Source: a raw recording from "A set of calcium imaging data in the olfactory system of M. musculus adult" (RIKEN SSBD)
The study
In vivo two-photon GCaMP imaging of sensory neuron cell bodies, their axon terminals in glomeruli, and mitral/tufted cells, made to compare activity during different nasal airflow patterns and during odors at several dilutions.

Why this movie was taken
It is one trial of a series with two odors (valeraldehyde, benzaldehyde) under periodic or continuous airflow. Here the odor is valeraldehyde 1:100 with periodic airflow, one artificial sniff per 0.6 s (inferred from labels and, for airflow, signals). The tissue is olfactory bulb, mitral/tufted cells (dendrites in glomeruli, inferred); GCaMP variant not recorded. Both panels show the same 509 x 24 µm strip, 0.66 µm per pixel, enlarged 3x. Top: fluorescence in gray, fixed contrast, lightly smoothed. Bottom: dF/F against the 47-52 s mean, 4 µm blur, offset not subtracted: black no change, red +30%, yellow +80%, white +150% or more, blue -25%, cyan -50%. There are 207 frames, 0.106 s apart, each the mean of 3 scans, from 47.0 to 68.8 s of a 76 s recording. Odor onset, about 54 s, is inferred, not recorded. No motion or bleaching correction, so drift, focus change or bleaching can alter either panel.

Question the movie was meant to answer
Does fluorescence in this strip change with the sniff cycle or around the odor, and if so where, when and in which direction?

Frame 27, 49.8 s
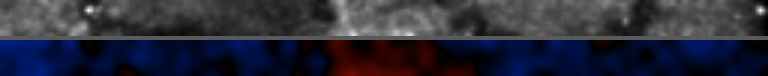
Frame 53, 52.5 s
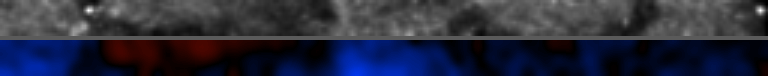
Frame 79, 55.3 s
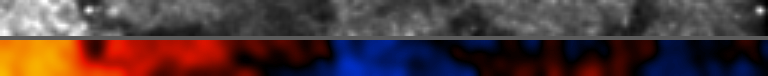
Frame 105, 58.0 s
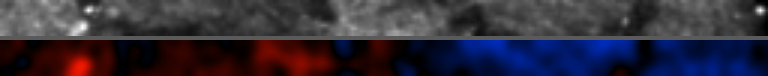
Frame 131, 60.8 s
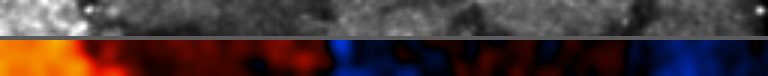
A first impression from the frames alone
The shared burst follows a missed airflow beat, so it may be partly rebound rather than odor drive. The central tufts are still below their mean at 55.3 s, when a peak was due, and the far-end tufts are at or below theirs as late as 55.7 s. Within about 0.3 s of that, every territory, including poorly modulated ones, reaches about +33% or more; by 56.3 s the lift is already weaker but still covers the strip. If airflow briefly stopped when the odor was switched on, sensory terminals and tufts could recover from adaptation or presynaptic inhibition, so that the next pulse evokes an unusually large response everywhere. The odor-specific part would then be only the end glomerulus and the late-phase tufts. This reading is a guess, but it would change what the broad response means.

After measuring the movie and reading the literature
Shared odor burst does not need missed sniff
When one odor arrived, one patch of the mouse smell center gave only half its usual response to the first air puff and then lit up with its neighbors on the next puff, but most neighboring patches answered that first puff, so a wholly missed puff is not the cause.

The tests that would settle the cause (recorded nasal flow, blank valve trials, an omitted pulse without odor) do not exist here. What follows separates what is seen from what is inferred.

Seen: before odor the whole strip follows the 0.6 s airflow rhythm. At odor onset the central territory stays below its mean for 0.83 s instead of 0.29 s, the far end gives a weak first peak, and at about 55.9 s all parts are bright together, 99% of pixels above +33%. The reader's description of those places is right.

A missed airflow beat is not. I divided the strip into 47 bins and asked how many reached their usual peak at that beat: 33 of 47 did, including all nine bins of the right territory between the two quiet ones; the quiet ones gave 0 of 13. In the repeat trial 38 of 47 passed, the center again 0 of 7, but the far end 5 of 6. Even the center rose by about half its usual amount. A pulse therefore reached the nose.

Nor is the next response unusually large in the relevant sense. In the central, right and far territories its rise is only 1.06-1.20 times a usual beat in both trials. It stands high because the floor before it had risen. Across the four periodic movies, later troughs went with smaller bursts, opposite to rebound, though odor excitation can shorten a trough and so bias that test.

Several measurements cut the other way. The right territory peaks 0.11 s late in both valeraldehyde trials. With benzaldehyde, three territories cross their mean 0.14-0.19 s late in both trials, and both continuous-flow trials dip just before onset, by up to 30%. A pulse delayed or weakened by up to about 0.15 s at valve switching remains plausible. It is not a lost beat, and more delay did not give a bigger burst. After benzaldehyde ends, one enlarged shared beat follows, so release from odor suppression may add something.

Inferred: odor arrives on a pulse, reduces or delays the first airflow response in some glomeruli, sums with the next beat, and then adapts. Whether the reduction is sensory, inhibitory or gradual odor arrival is untested. Averaging three scans, the narrow strip and the unsubtracted offset limit timing and percentages, but cannot remove one territory's beat alone. The nearest opened paper, PMC8059884, reports such suppression, adaptation and biphasic responses on these dendrites. What is left is one timing detail, in one glomerulus, two trials, one odor. The likely source paper could not be opened.

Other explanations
1. A whole pulse missed, then rebound: about 3%. For: D and F fail the first peak (0/13 bins). Against: A, B, C, E pass (27/27 bins); in trial 143 F also passes (5/6); the burst rise is near usual.
2. Pulse delayed or weakened by up to about 0.1-0.15 s at valve switching: about 40% that it exists, about 10% that it sets the size of the burst. For: E peaks 0.11 s late in both valeraldehyde trials; A, C, E cross 0.14-0.19 s late with benzaldehyde; continuous-flow dips to -30% (E in 137, z -8.2) and -22% (F in 140, z -3.6). Against: A and B are early with valeraldehyde, B and F hardly late with benzaldehyde; more delay goes with smaller bursts. Fast odor suppression could make the same dips.
3. Release from odor suppression adds to the second beat in D: about 25%. For: after benzaldehyde stops, E gives 45 and 49% then 33% (usual 24, 21%) with no lost beat. Against: D's rise is only 1.06-1.15 times usual; E has the larger burst without reduction.
4. Gradual odor arrival: about 50% as a contributor. For: A 115 then 137%. Against: B 135 then 114%.
5. Motion, focus, scattered light: about 3%.

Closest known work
NEAREST: PMC8059884 (passages opened), glutamate and calcium on mitral/tufted dendrites over repeated inhalations. Same: odor- and glomerulus-specific onset transients, suppression, adaptation, facilitation and biphasic responses. Left as new: only the timing detail in one glomerulus, an airflow beat halved by the first odor pulse and recovered on the second, in 2 of 2 trials of one odor.
PMC6597857 (passages opened): artificial inhalation; suppression by odor or clean air. Differs: 0.25 Hz single inhalations.
PMC3027679 (passages opened): nasal flow patterns some mitral/tufted cells. Differs: rat electrophysiology, no omitted beat.
PMC3610170 (passages opened): odor offset can give apparent responses from sniff changes. Differs: own breathing.
PMC13116878 (passages opened): airflow-responsive glomeruli, cites the likely source.
PMC3578271 (abstract only): onset and offset coding by juxtaglomerular cells.

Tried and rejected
- A dropped pulse: rejected, 33/47 and 38/47 bins reach their usual first-beat peak; the same measure passes at least 44/47 in every baseline beat of these trials and detects D's failure in 0/7.
- Claim in my first draft that E was 'on time': withdrawn; it is 0.11 s late at its peak.
- Gap size against burst: Spearman -0.84 with delay and +0.75 with depth change over 24 movie-territory pairs; negative in 4 of 4 movies; within territory -1.0 to 0.0. Points are not independent, so no P value is claimed.
- Baseline trough depth against next peak: mixed signs, -0.72 to +0.61, no answer.
- Processing of the movie: each frame averages 3 scans (0.106 s), so timing below about 0.05 s is uncertain, but this cannot remove a beat from one territory and leave it in the next. The 24 µm strip leaves out the rest of each glomerulus. Detector offset is not subtracted, so percentages are too low and not comparable between bright and dark territories; ratios to each bin's own beat avoid this. Out-of-focus light is unlikely to make the burst, since D is dark while A and B are brightest. The 47-68.8 s excerpt hides earlier history, not the onset.

